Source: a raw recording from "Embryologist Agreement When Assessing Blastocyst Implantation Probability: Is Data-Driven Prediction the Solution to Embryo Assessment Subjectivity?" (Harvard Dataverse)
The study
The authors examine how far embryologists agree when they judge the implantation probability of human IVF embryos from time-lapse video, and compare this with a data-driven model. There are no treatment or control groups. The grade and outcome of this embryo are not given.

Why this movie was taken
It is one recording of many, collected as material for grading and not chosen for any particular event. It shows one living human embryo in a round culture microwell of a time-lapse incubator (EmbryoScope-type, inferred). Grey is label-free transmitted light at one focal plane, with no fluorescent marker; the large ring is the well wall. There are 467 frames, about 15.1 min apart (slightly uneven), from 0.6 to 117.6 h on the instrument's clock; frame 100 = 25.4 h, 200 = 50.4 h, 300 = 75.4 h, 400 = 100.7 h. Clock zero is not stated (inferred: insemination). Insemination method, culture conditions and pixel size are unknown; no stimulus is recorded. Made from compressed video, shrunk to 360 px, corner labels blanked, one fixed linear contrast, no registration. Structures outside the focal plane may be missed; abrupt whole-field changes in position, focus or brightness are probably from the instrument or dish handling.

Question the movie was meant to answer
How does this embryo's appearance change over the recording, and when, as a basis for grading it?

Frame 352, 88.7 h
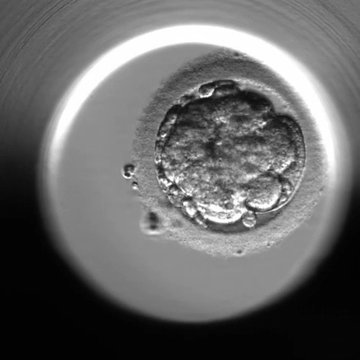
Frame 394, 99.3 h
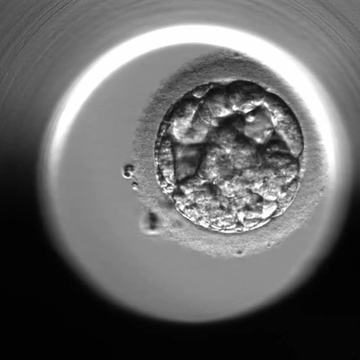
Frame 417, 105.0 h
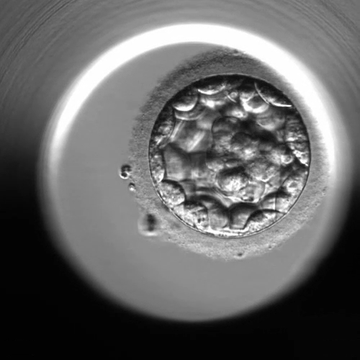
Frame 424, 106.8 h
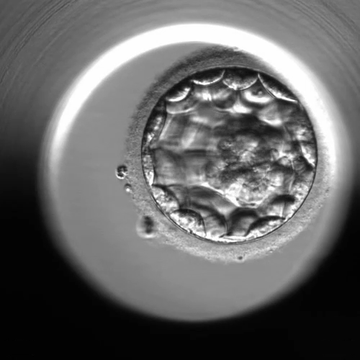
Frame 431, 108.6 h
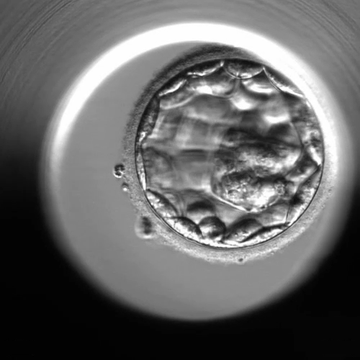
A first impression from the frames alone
Small bodies seen at collapse may be the old fragments re-emerging, not buckled trophectoderm. At 88.7-90.7 h small bodies rim the compacted mass along this flank. They become indistinct as the embryo presses on the zona. At 114.3 h, when pressure falls, a row of similar small granular bodies lies against the zona there, with larger cells projecting behind it. Two layers fit fragments trapped outside the epithelium and rounding up once released. The notes read them as buckled cells, and their replacement by lens-shaped cells at 115.1 h favours that reading, but reflattened fragments could look similar. If they are fragments, they survived at least a day outside the epithelium.

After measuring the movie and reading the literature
Fragments outside a blastocyst show during shrinking
In one human embryo, small bodies outside the main cell mass kept their places against the shell while the cavity formed and showed more clearly when the embryo briefly shrank at 101.8 h; a row at the larger collapse at 114.3 h lies outside whole cells and is probably, but not traceably, the same old material, as published work would predict.

This embryo fragmented heavily at its first division, leaving a belt of small bodies on the left and lower-left. At compaction a row of small bodies lies outside the main mass on the same side, against the zona, clearest at 88-98 h. That these are the first bodies is inferred from place; the rim could not be matched across the intervening cleavage stages.

The first reader asked whether the row at the 114.3 h collapse is this old material or buckled trophectoderm. Body-by-body descent from the earlier row was tested and came out negative: 26 of 57 earlier frames match 454 better than shifted controls, which is chance. The bodies also look larger, the row is thicker than the whole wall before collapse by eye, and texture rises on other flanks too. These count against a simple return of old fragments.

The row itself is real, and its layer can be judged. At 453 small bodies sit on the zona outside an intact lens-shaped cell. At 454-455 a full row lies outside rounded cells. At 456 it is reduced to thin slabs still outside re-spreading cells, and at 457 it is indistinct. The lens-shaped cells press on the row rather than replace it. This speaks against buckled cells, but a bleb left on the zona by the retreating sheet would look similar.

An earlier, smaller contraction at 101.8 h gives the stronger evidence. The rim there matches the rim of 88-97 h at the same angles in 39 of 39 reference frames. The match is better than just before the contraction in 15 of 15 (0.58 against 0.42), and a deeper layer shows no such recovery. The rim had dimmed, not vanished. Recovery appears in two of three sub-sectors, not in the third nor in the lower rim, and the match is lost by 103.5 h.

So, in this one embryo, bodies outside the epithelium persisted in place into early cavitation and became conspicuous on contraction. Old fragments remain the likeliest main part of the later row (about 60%), with trophectoderm blebs next (25-30%) and buckled cells about 10%. Whether pressure is the cause, and whether the bodies hold nuclei, is untested. The images are one focal plane without averaging; overlap in depth could exaggerate the row.

Two other movies reach the blastocyst stage but contract mildly and show no row, by eye. The source paper was not found; the record does not mention this. A 2022 review already states that fragments hidden during expansion become visible in the human blastocyst at collapse or contraction (PMC8836137). The finding is an example of a known event.

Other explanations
1. Trophectoderm blebs or foot-pieces left on the zona as the sheet pulls in. For: onset within one 15-min frame, larger bodies, thickness excess, no positional match, texture rise on other flanks. Against: small bodies already outside an intact cell at 453; fragments known to be there. About 25-30% as main source at 114.3 h.
2. Buckled trophectoderm cells (the notes' reading). For: lens-shaped cells line the zona by 457. Against: whole rounded cells, one with an apparent nucleus, lie behind the row at 455, and it flattens outside them. About 10%.
3. Excluded cells rather than anuclear fragments: not separable without a nuclear label; would still be material outside the epithelium.
4. Focus change, projection or compression: zona debris and texture stay put, and recovery at 404 is limited to the rim depth. Under 3% for the row existing, but overlap in depth may exaggerate its thickness.

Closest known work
Nearest: PMC8836137 (opened), a review of human embryo fragmentation. It says fragments commonly stay out of the blastocyst, are not very visible as the cavity grows and the zona thins, and are more visible at collapse or contraction, when cells, fragments or debris become clear in the perivitelline space; the Figure 3 caption lists collapsing blastocysts. Same phenomenon and explanation. Left as new: only the position tracking of one rim over 88-102 h in one embryo.
PMC7813684 (opened): bovine; more than 42% of expanded blastocysts had cells or fragments under the zona, hard to see before zona removal. Differs in species and method.
PMC6077517 (opened): human fragmented embryo in an EmbryoScope; fragments pushed aside, collapse and re-expansion, live birth.
PMC10310642 and PMC8356461 (opened): genetic analysis of debris left after hatching; not about collapse.
PMC13059644 (opened in part): collapses correlate with fragmentation; no tracking.

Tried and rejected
Automatic wide zona search locked onto the outer zona; replaced by hand-seeded fits, residual MAD mostly 0.3-1.2 px, 1.6 at frame 414. Arc autocorrelation width, meant for body size, did not discriminate. Peak spacing (11.5 px at 361, 10.5 at 454) counts light and dark sides separately and is not body size. Texture SD is not flank-specific. Matching 352-408 to 454 failed; matching the early belt (178-258) to 361 failed. Match in sub-sector 150-180 at 454 was set aside as post hoc. One script failed on a missing module.

